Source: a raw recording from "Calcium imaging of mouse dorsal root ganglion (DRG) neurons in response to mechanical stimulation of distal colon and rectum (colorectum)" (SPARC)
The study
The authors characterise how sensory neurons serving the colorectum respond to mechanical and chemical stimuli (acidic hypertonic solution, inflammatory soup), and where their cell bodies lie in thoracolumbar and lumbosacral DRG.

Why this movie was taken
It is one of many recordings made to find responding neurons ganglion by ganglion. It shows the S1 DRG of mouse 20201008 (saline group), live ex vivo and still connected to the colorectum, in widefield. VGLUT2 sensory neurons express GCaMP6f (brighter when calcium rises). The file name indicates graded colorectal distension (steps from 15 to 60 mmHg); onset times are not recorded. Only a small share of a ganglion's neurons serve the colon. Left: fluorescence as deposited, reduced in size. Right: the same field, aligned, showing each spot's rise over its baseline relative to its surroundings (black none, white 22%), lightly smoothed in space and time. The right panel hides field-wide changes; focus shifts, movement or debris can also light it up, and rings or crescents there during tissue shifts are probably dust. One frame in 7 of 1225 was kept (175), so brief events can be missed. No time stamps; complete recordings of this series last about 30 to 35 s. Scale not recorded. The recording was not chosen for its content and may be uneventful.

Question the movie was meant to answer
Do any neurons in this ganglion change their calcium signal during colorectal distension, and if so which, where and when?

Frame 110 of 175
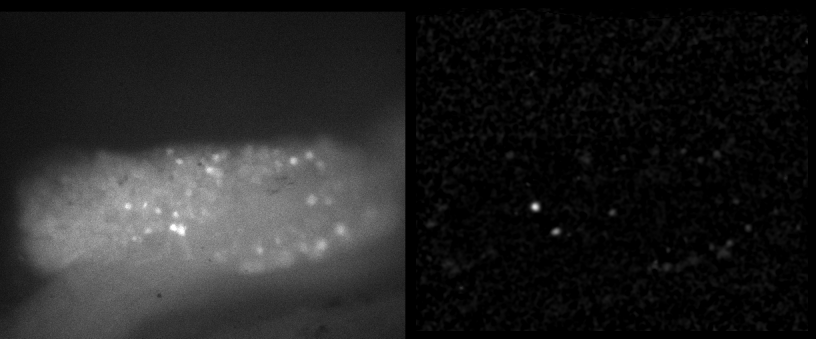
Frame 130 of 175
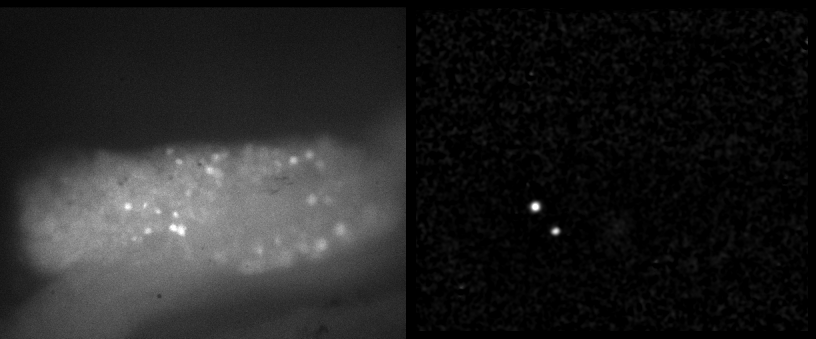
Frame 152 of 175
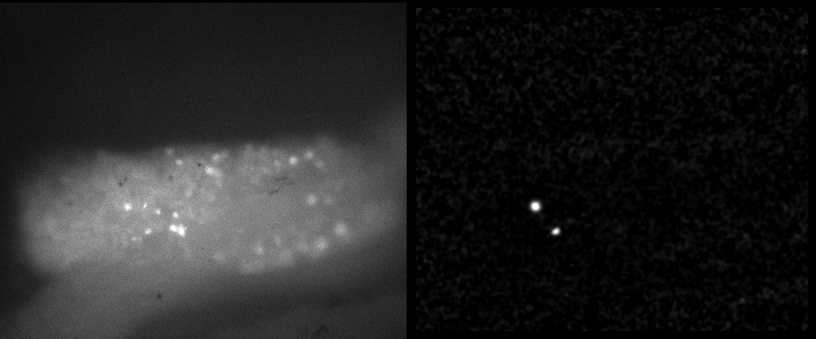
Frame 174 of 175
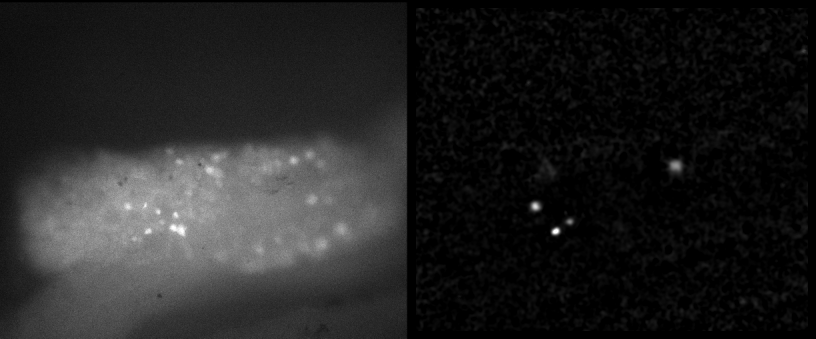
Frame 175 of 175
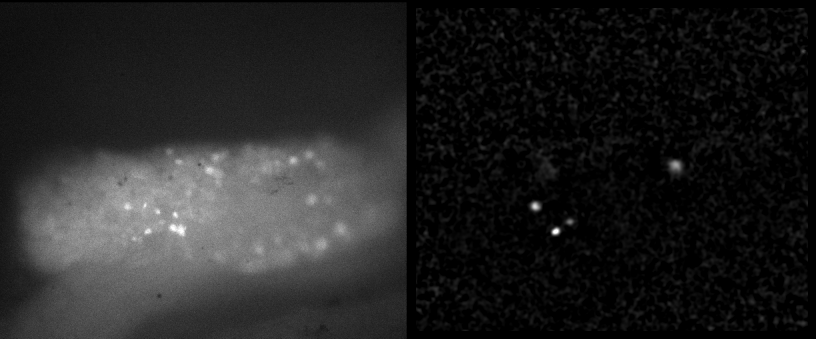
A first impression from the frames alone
Firing-like calcium outlasts the last distension, after prompt clearance in earlier pauses. Seen: after the return of the ganglion at about frame 129, both somata stay bright to the end of the recording (about 9 s if a frame is 0.2 s). After step 2 both fell to near rest within about 1.5 s, and after step 3 they fell to a remnant (third) and about half (small). The pauses therefore leave progressively more calcium, then none is cleared. The pair also diverges: the third fades slowly while the small soma holds or rises. Known: after a large calcium load, mitochondria in sensory neurons can release calcium slowly and hold a plateau without spikes. Inference: either after-discharge triggered by the strongest or fourth stretch, incomplete gut relaxation, or a mitochondrial plateau. A plateau fits the third soma's slow fade better than the small soma's later rise, which needs renewed entry. Stretch afferents that keep signalling after release would matter for visceral pain.

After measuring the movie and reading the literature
Two colon-responsive cells stay lit after stretching
In one run, two of three nerve cells that brightened during colon stretching stayed bright for over 9 seconds after the last stretch seemed to end, but the one of these two that could be checked in a second run went dark, so the cause and generality are open.

What fails or is missing comes first. No pressure, spikes or nerve block accompany this movie, so the cause is untested. In the one cell that could be checked in a second run, the effect did not repeat.

What is seen: the mouse colorectum was stretched in steps while its sensory cell bodies were filmed in the S1 ganglion. The alignment border shows four displaced blocks, the last ending at frame 129. They match the paper's 5-s steps, so one frame is about 0.2 s (inference). Of three somata that respond strongly in the central group, two stay lit to the end. The third soma holds near +40% for about 3 s and fades to +28%; the small soma climbs to +37%. An unbiased screen finds only four spots above +4% at the end: these two and two that were dark in all four steps. About fifty control spots stay within about 2%. Part of the small soma's jump at release may be focus, and the third soma's peaks are partly clipped. Skipping frames can hide brief events but cannot make a plateau of 46 kept frames.

What is inferred: the third soma reached the same level in step 3 and lost most of it within seconds, still under displacement. Two unlit spots came on after release, which slow clearance cannot explain. Both favour continued or renewed firing. A sister study says the signal usually returns to baseline in 1-2 s in such somata. Against this, step 4 loaded the third soma about 1.3 times more than step 3, its fade is smooth, and a plateau without spikes remains possible for that cell.

In the second run of this ganglion, at another focus, the third soma should have ended at +11% if it behaved alike. It ended near 0, with noise of 0.7%. But its step-4 response was much shorter, so the two runs are not matched; the small soma could not be tested. Of three other distension movies, one T13 ganglion has a soma lit from the last block to the end, one has only an onset after a block, and one could not be timed. The similar T13 movie also has a cell that bursts without any visible step, so coincidence is a live option.

The nearest paper opened, PMC6513768, uses the same method and steps; the parts read do not describe signal after release. After-discharge in primary afferents is known in another nerve (abstract only). Verdict: a real signal in two cells of one run, probably firing, cause and generality unresolved.

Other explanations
1. Slow calcium clearance or mitochondrial plateau without spikes, about 25%. For: smooth fade; step-4 load about 1.3 times step 3; in Lyr2, where the step-4 burst was short, the soma cleared. Against: fast fall from a similar peak in step 3; later rise of the small soma; late spots that were never loaded. It could still hold for the third soma alone.
2. Residual gut load or slow valve release (within the 30% above). For: no pressure trace; late recruitment. Against: displacement returned to the level of earlier pauses; in Lyr2, a different run, a step-following soma at (253,255) fell to baseline 1-2 s after release.
3. Spontaneous or contraction-linked activity unrelated to release, about 18%. For: timing differs between runs; the T13 bursts. Not excluded.
4. Cell injury or deterioration, about 10%. For: slow late rises in several spots. Against: the third soma is recovering.
5. Focus, motion or processing artefact, about 5% for the persistence; more likely for part of the small soma's jump. Against: raw ratio traces, flat controls. Light from the small soma is unlikely to explain the late spot beside it: that spot stayed at about -0.6% when the small soma was at +23% in step 3, and their detrended correlation is 0.05.

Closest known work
Nearest opened: PMC6513768 (parts). Same: lab, ex vivo GCaMP6f method, 5-s steps, S1 included. It says fluorescence usually returns to baseline in 1-2 s in DRG somata and that accumulated signal above 4 Hz stands in for firing rate. Differs: persistence after release not described in the parts read (Fig 3B traces not seen). Left as new: the post-release signal in 2 of 3 step-responsive somata of one run, cause unknown.
PMC7991386 (opened, parts): source paper; same difference; single-spike transients of 1.31 s at 0.5 Hz.
PMC3791392 (opened, search hits only): stretch-activated calcium in mouse rectal afferent endings; no post-release statement found.
PMC6288476 (opened, search hits only): review of colorectal afferent classes; no after-discharge passage found.
PMC4220011 (opened, search hits only), PMC13254814 (opened, search words gave no match): colon and bladder distension; nothing found on this.
PMC2829527 (not opened, abstract): mechanically evoked after-discharges in Aδ fibres of the inferior alveolar nerve, higher after transection; different nerve and injured state.

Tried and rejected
Missing tests, not possible here: pressure or diameter record, spike record, nerve block, recording beyond frame 175, all 1225 raw frames.
Run on re-check: unbiased screen with negative-going count; expected against observed end level in Lyr2; load in step 3 against step 4; light bleed between neighbours. The Lyr2 screen is less clean: 29 spots but 31 negative-going ones, and 10 spots above +4% at the end against 12 below -4%, so small late changes there mean nothing.
Rejected: phase correlation of the left panel as a motion measure (already aligned; border used instead); a first pass on stacked movies that cut the wrong half (redone). Not supported: purely load-driven stepwise build-up, because the third soma cleared during step 3 while displacement continued.
Searches returned no direct match for visceral after-discharge or mitochondrial plateaus.
Processing: the traces use the raw left panel, but that is aligned, 8-bit, reduced in size and one frame in 7. Subsampling can hide brief spikes; it cannot create a plateau of 46 consecutive kept frames. The rise map's baseline and smoothing were not used for the numbers, except to find cells.

